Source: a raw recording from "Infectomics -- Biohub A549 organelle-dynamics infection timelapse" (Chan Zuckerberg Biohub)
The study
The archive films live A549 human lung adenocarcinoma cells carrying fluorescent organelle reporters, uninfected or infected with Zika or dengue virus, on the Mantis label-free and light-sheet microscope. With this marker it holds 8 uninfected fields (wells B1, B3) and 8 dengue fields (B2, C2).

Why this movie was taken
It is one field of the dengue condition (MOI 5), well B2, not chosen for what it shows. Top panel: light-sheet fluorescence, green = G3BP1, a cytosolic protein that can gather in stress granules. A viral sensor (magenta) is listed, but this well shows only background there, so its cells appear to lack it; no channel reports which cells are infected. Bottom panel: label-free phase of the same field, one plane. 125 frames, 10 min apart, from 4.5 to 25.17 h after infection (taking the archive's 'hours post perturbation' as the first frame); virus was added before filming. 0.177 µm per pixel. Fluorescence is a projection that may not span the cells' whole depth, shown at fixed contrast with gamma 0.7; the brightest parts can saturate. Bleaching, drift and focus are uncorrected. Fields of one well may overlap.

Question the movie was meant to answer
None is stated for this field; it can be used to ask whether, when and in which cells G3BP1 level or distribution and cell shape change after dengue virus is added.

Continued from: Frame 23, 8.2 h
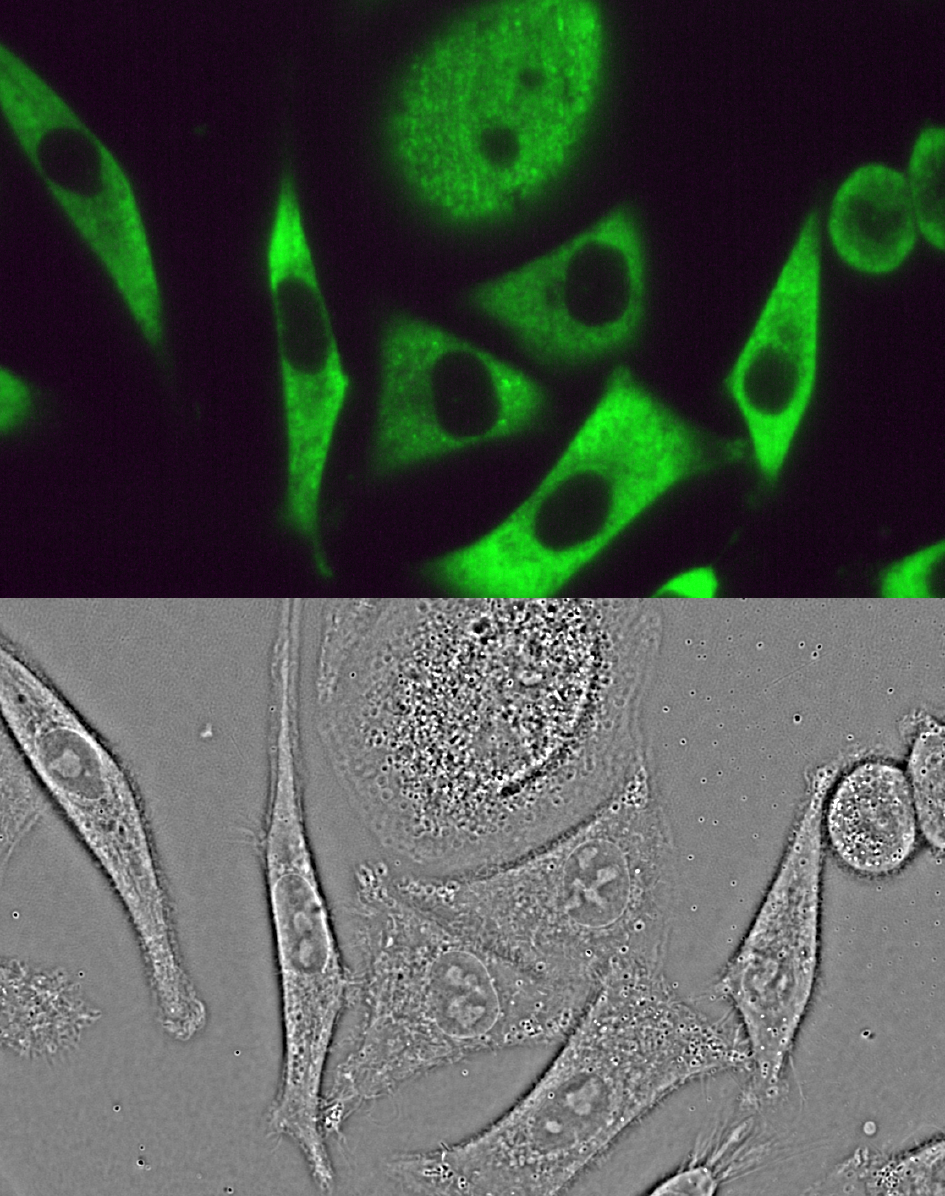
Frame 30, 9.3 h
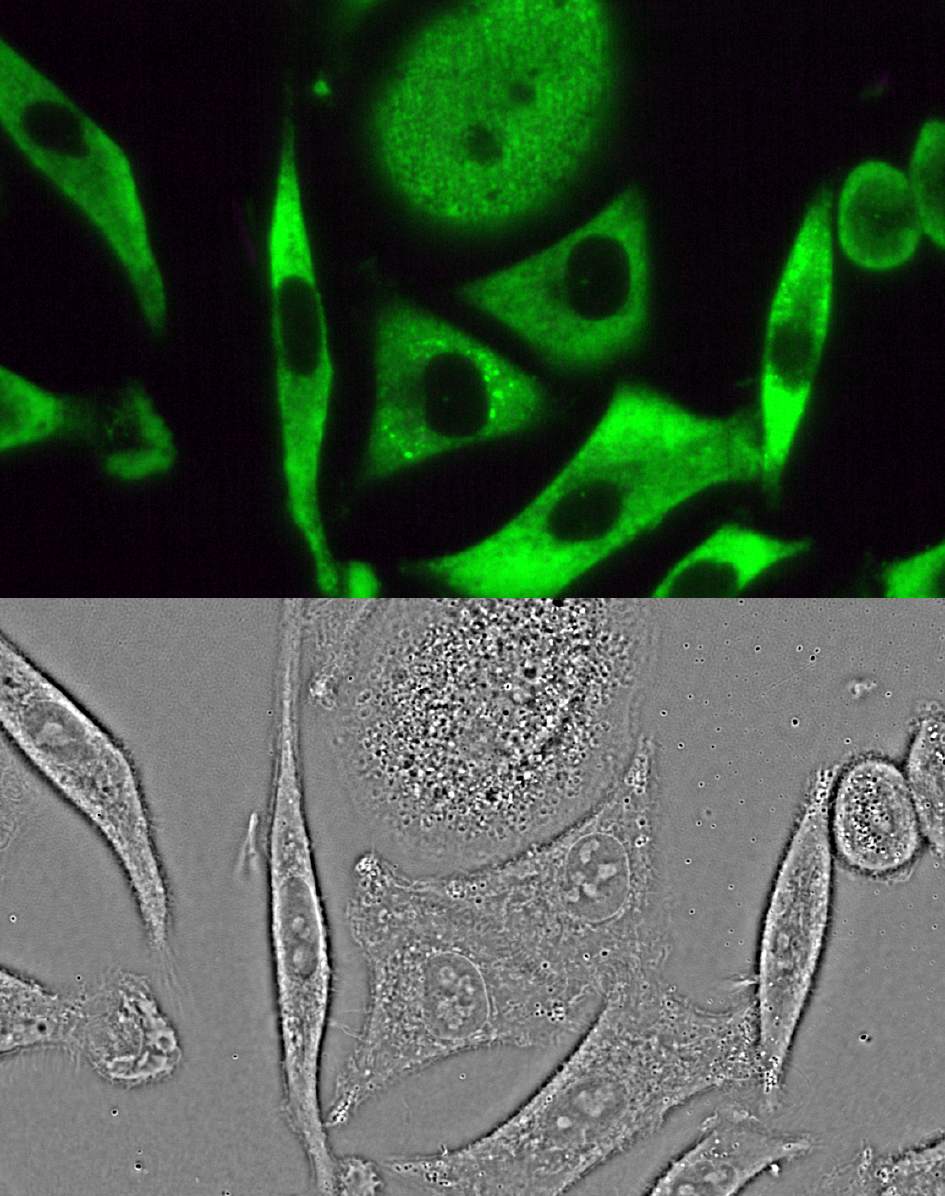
The left triangular cell sustains its G3BP1 foci, which strengthens the stress-granule reading. The foci multiply by 8.5 h and, though fainter at 8.8 and 9.2 h, are brightest by 9.3 h, crowding the nucleus and dotting the outer cytoplasm. Neighbours also soften slightly in the dim frames, so focus may explain some of that flicker; granules dissolving and reassembling are possible but unproven. Stalled mRNAs probably keep recruiting G3BP1, while much of the protein stays diffuse, suggesting a partial response. PKR sensing viral RNA remains a guess. The cell keeps its shape and nucleus, and its cluster neighbours remain smooth, so the trigger is probably specific to this cell.

The upper daughter straightens into a narrow spindle and looks grainier above its nucleus at 9.3 h, too recent to call granules. Its probable sister spreads back toward it. The cell at the left margin repeatedly ruffles and withdraws, then pushes out a large G3BP1-containing front by 9.3 h, while the leftmost spindle cell retracts its tip, leaving fibres.

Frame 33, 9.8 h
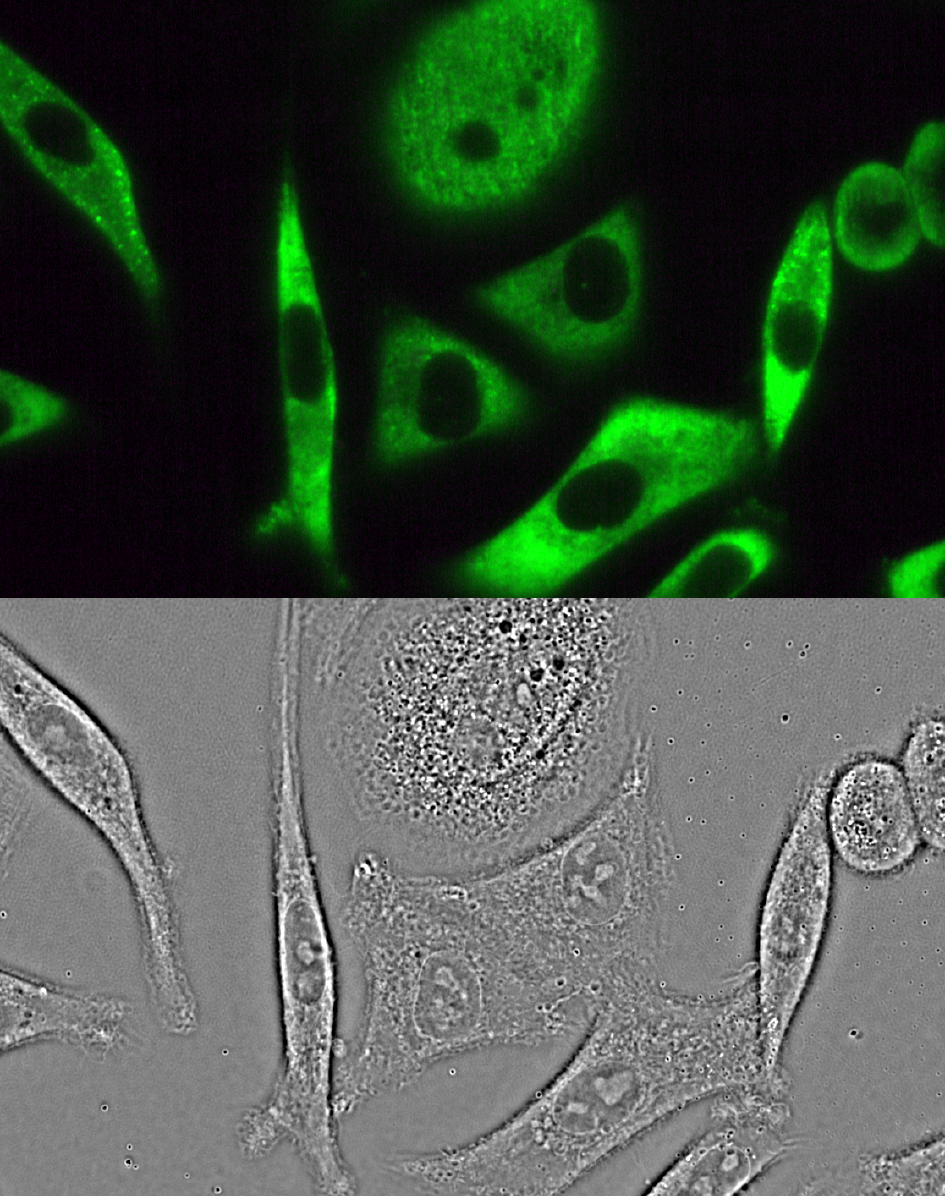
G3BP1 condensation is probably spreading to more cells, though not in step. The leftmost spindle cell stays smooth through 9.7 h, then by 9.8 h shows puncta along its cytoplasm, mostly toward its leading tip. This is a new stress-granule candidate that still needs to persist. The upper daughter keeps its grain above the nucleus in every frame, and distinct puncta now make it a stronger candidate. The left triangular cell retains its perinuclear foci, but they dim at 9.5 and 9.8 h just as thin cell edges vanish nearby, so focal height, rather than granule disassembly, best explains that flicker. Staggered onset would fit cells crossing a PKR-eIF2α threshold at different times, but infection remains unreported and other stresses could do the same.

Motility continues, so these cells are not collapsing: the leftmost spindle cell extends a blunt new front, and the central spindle cell opens a side ruffle by 9.7 h. The left-margin cell withdraws its large front by 9.5 h, leaving retraction fibres.

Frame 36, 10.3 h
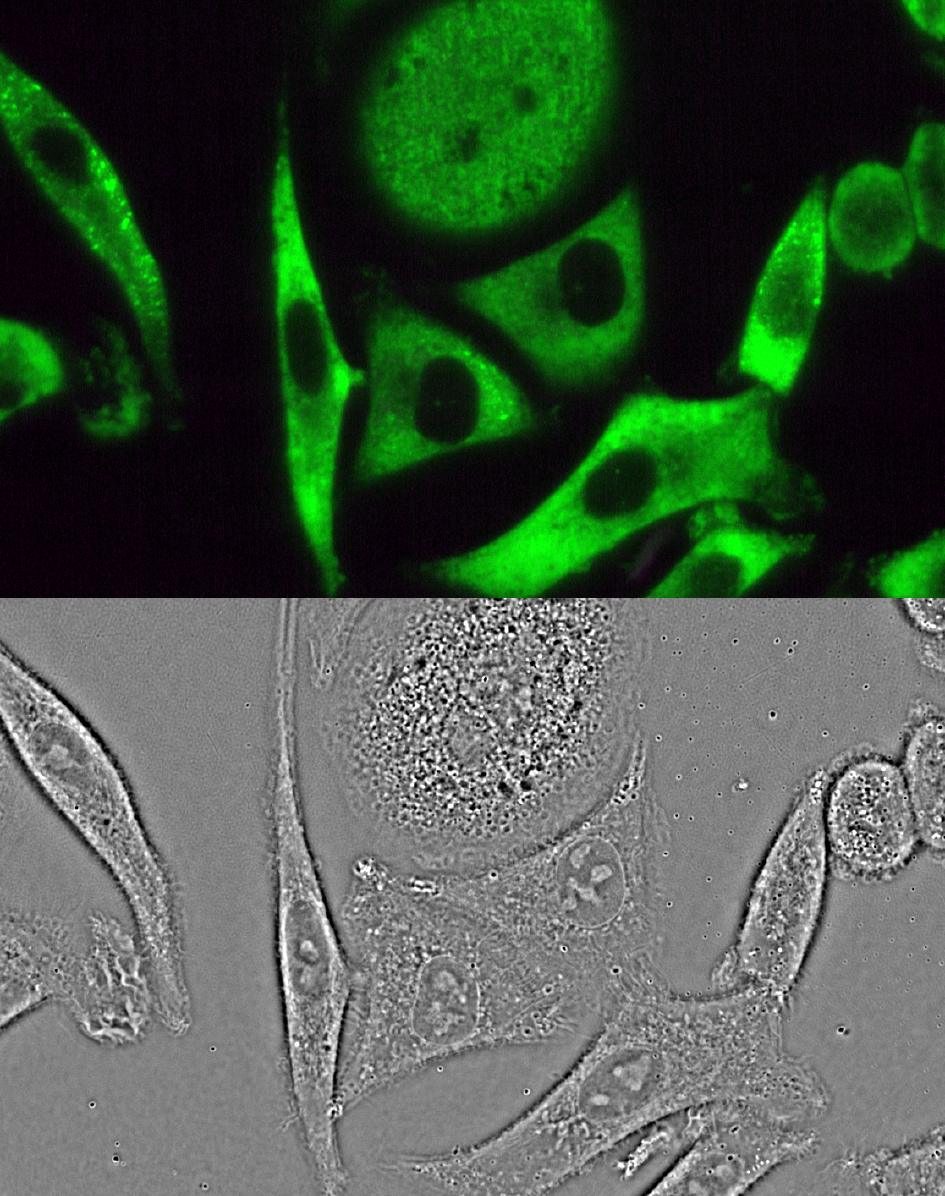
The leftmost spindle cell is sustaining G3BP1 condensation, turning the earlier candidate into a convincing stress-granule response: its puncta persist in every frame since 9.8 h, and become brighter and more crowded from the nucleus to the leading tip. The left triangular cell also keeps its foci, densest beside the nucleus on the side facing its neighbours. The other cluster cells and the central spindle cell remain smooth, so conditions shared across the field do not explain it. Initiation has probably stalled cell by cell; whether dengue RNA is the trigger stays open.

The upper daughter lets go of its tapered tail by 10.0 h, leaving retraction fibres and a blunt end full of G3BP1. Its puncta survive farther up; the bright end probably reflects thicker cytoplasm. Myosin contraction probably drives this recoil. The curved neighbour then pushes a ruffled front past the vacated contact by 10.2–10.3 h.

The left-margin cell rebuilds a folded ruffle reaching the leftmost spindle's tip, while the central spindle swaps its lower ruffle for one facing the triangular cell, shrunk to a spike by 10.2 h.

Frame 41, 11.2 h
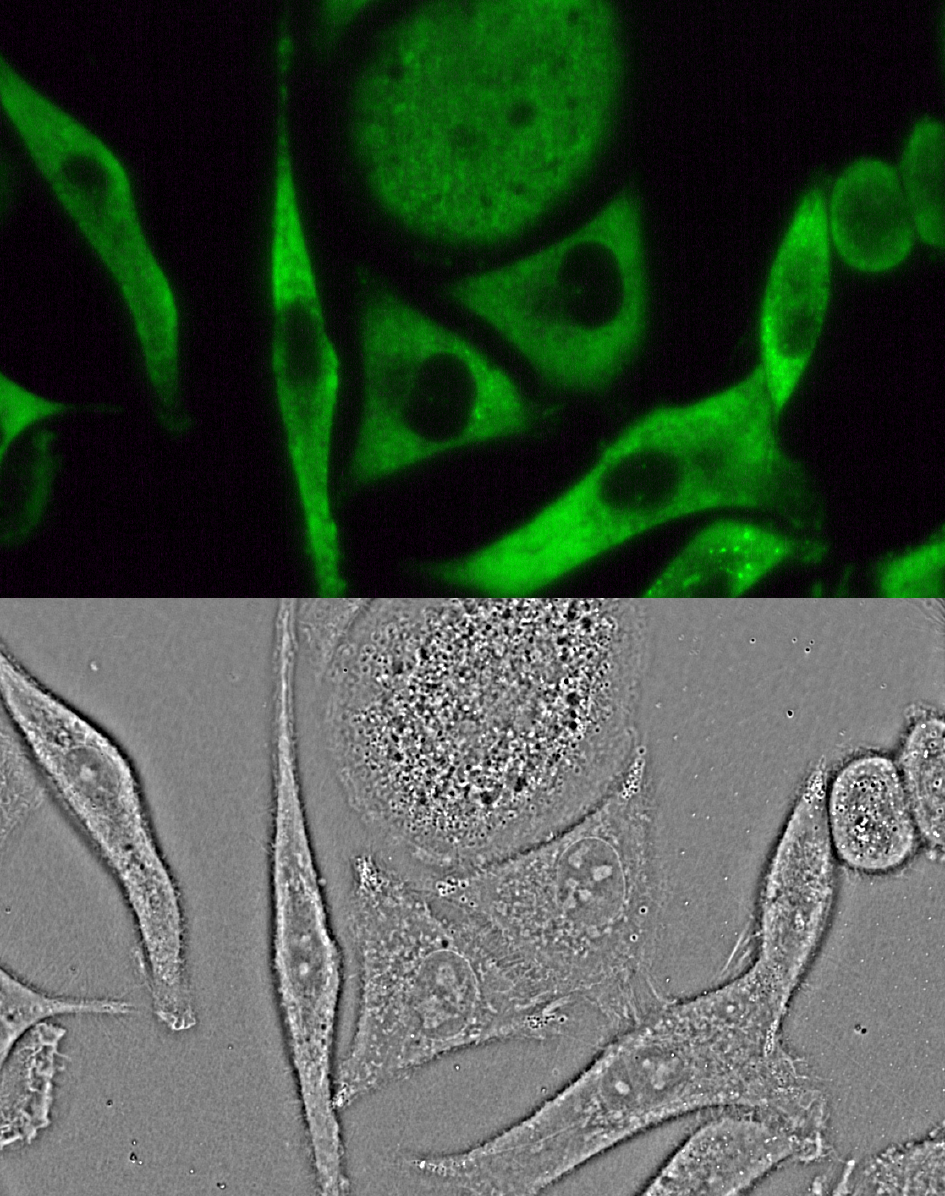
The leftmost spindle cell is probably dissolving its stress granules: its G3BP1 puncta thin out at 10.5 h, are almost gone by 10.7 h and do not return by 11.2 h. Its nuclear edge stays crisp through 11.0 h, so defocus alone is a poor explanation. Translation may have resumed through GADD34-PP1 dephosphorylating eIF2α, as in the granule cycles described for hepatitis C virus-infected cells (PMC4996823), but viral suppression of granules would look the same.

Meanwhile, the cell below the curved neighbour, at the field's edge, switches from smooth cytosol at 10.5 h to distinct G3BP1 puncta by 10.7 h and keeps them through 11.2 h, making it a strong new candidate. The left triangular cell keeps fewer, dimmer perinuclear foci, and the upper daughter a few puncta. Stress therefore seems to switch on and off cell by cell; infection remains unreported.

The upper daughter pulls in its blunt end by 10.7 h, then tapers onto the curved neighbour again. The left-margin cell collapses its ruffle to retraction fibres, extends a thin process to the spindle's tip by 10.8 h, and opens a separate ruffle by 11.2 h.

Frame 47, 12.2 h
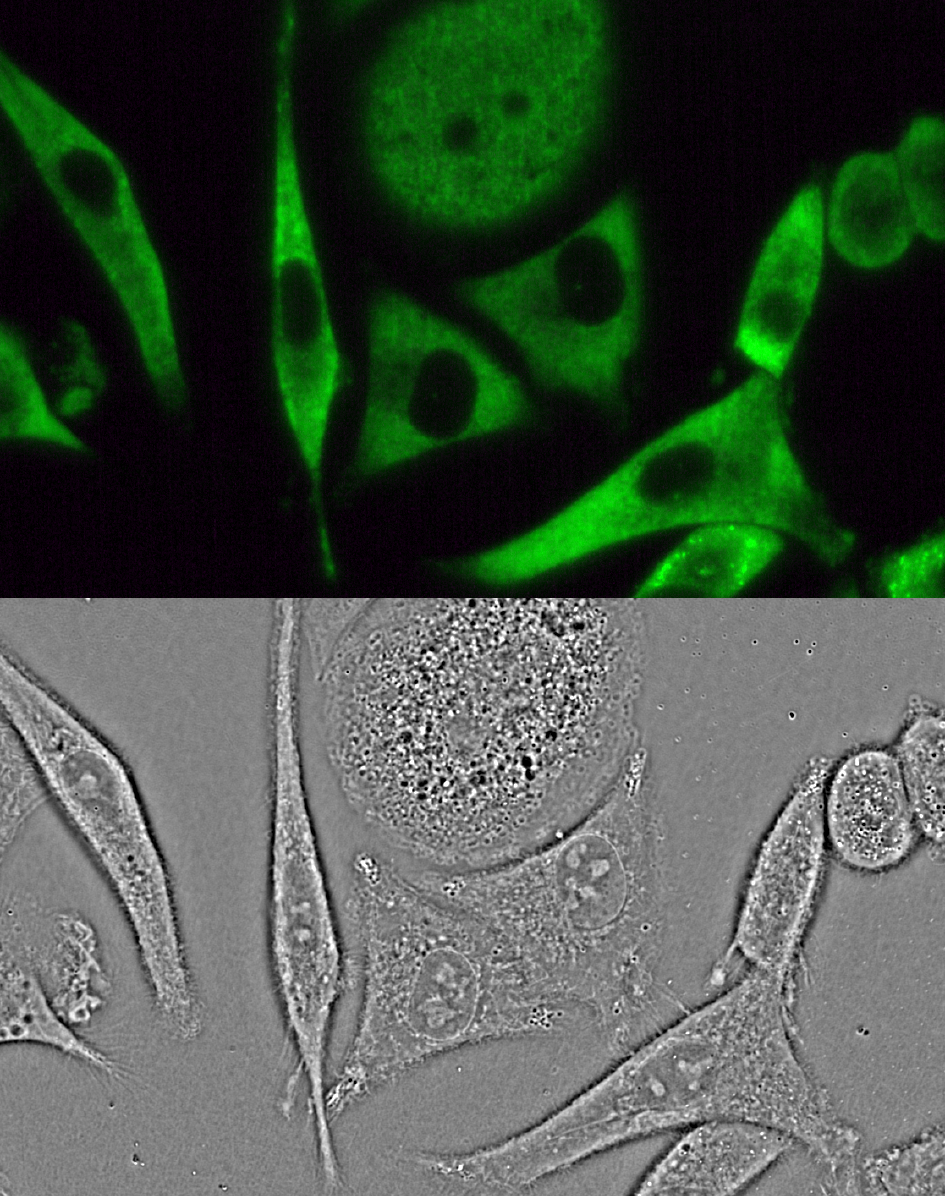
The left triangular cell is probably dissolving its stress granules, as the leftmost spindle cell did earlier. Its perinuclear G3BP1 foci flare at 11.3 h, fade to fine specks by 11.5–12.0 h and are almost gone by 12.2 h. Its nuclear edge stays sharp and bright puncta persist in the cell at the lower edge, so defocus is a poor explanation. Released mRNAs may be returning to translation, or virus may be dismantling granules; G3BP1 alone cannot separate these.

The lower-edge cell sustains its puncta for the whole hour, making its stress-granule response convincing. A neighbour in the corner now also looks speckled, a candidate that must persist. The leftmost spindle cell remains smooth, so its dissolution has lasted about 1.5 h.

The upper daughter shortens from 11.3 h into a blunt, G3BP1-rich rear and loses distinct puncta, though that bright, thick cytoplasm could hide some. The central spindle cell draws its lower end into a thin tail, probably by myosin contraction, while the left-margin cell keeps cycling its ruffles.

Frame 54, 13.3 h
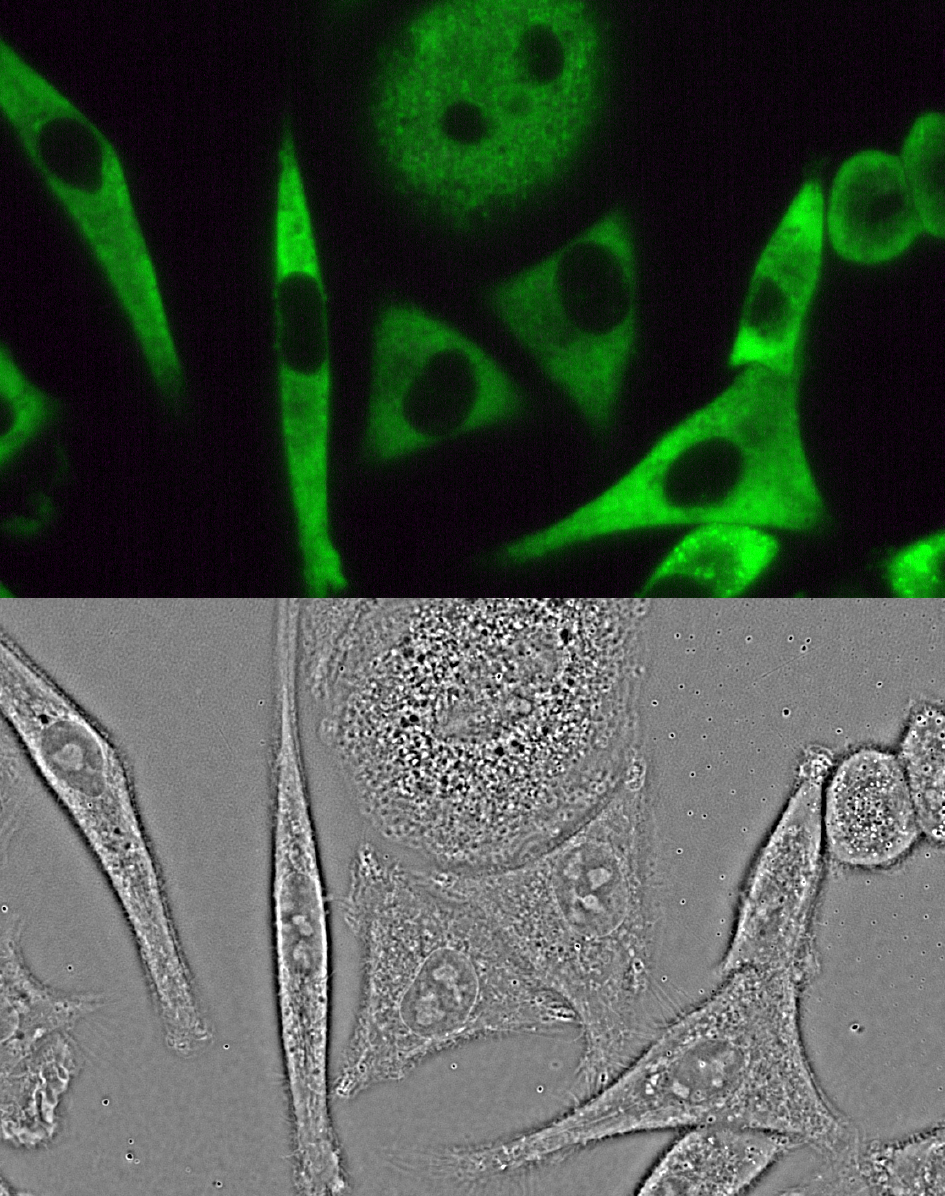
G3BP1 condensation is maturing in one cell while the two cells that lost their granules remain recovered. The corner cell turns its fine speckles of 12.2 h into brighter puncta by 12.5 h and a few large clumps by 12.8–13.3 h, confirming that candidate. Liquid-like granules typically coarsen this way, by fusing and continuing to recruit G3BP1. The lower-edge cell also keeps bright puncta throughout, more than 2.5 h after they appeared. By contrast, the left triangular cell stays smooth for this whole hour and the leftmost spindle cell has now been smooth for about 2.5 h, so granule lifetime differs between cells. The curved neighbour's cytosol is still smooth at 13.3 h. The giant cell's margin looks grainier by 13.2–13.3 h, but thin cell edges fade here too, so a focal shift could explain this.

The central spindle cell reverses polarity again: it withdraws its thin tail by 12.5 h, then by 12.8 h drives a broad ruffled front the same way as its opposite process thins. Actin assembly at that front and rear contraction probably move cytosol forward. The upper daughter contracts to a narrow neck at 12.5 h, then re-elongates without losing its neighbour. The left-margin cell ruffles onto the leftmost spindle's tip at 12.3 h, withdraws, and ruffles again by 13.3 h.

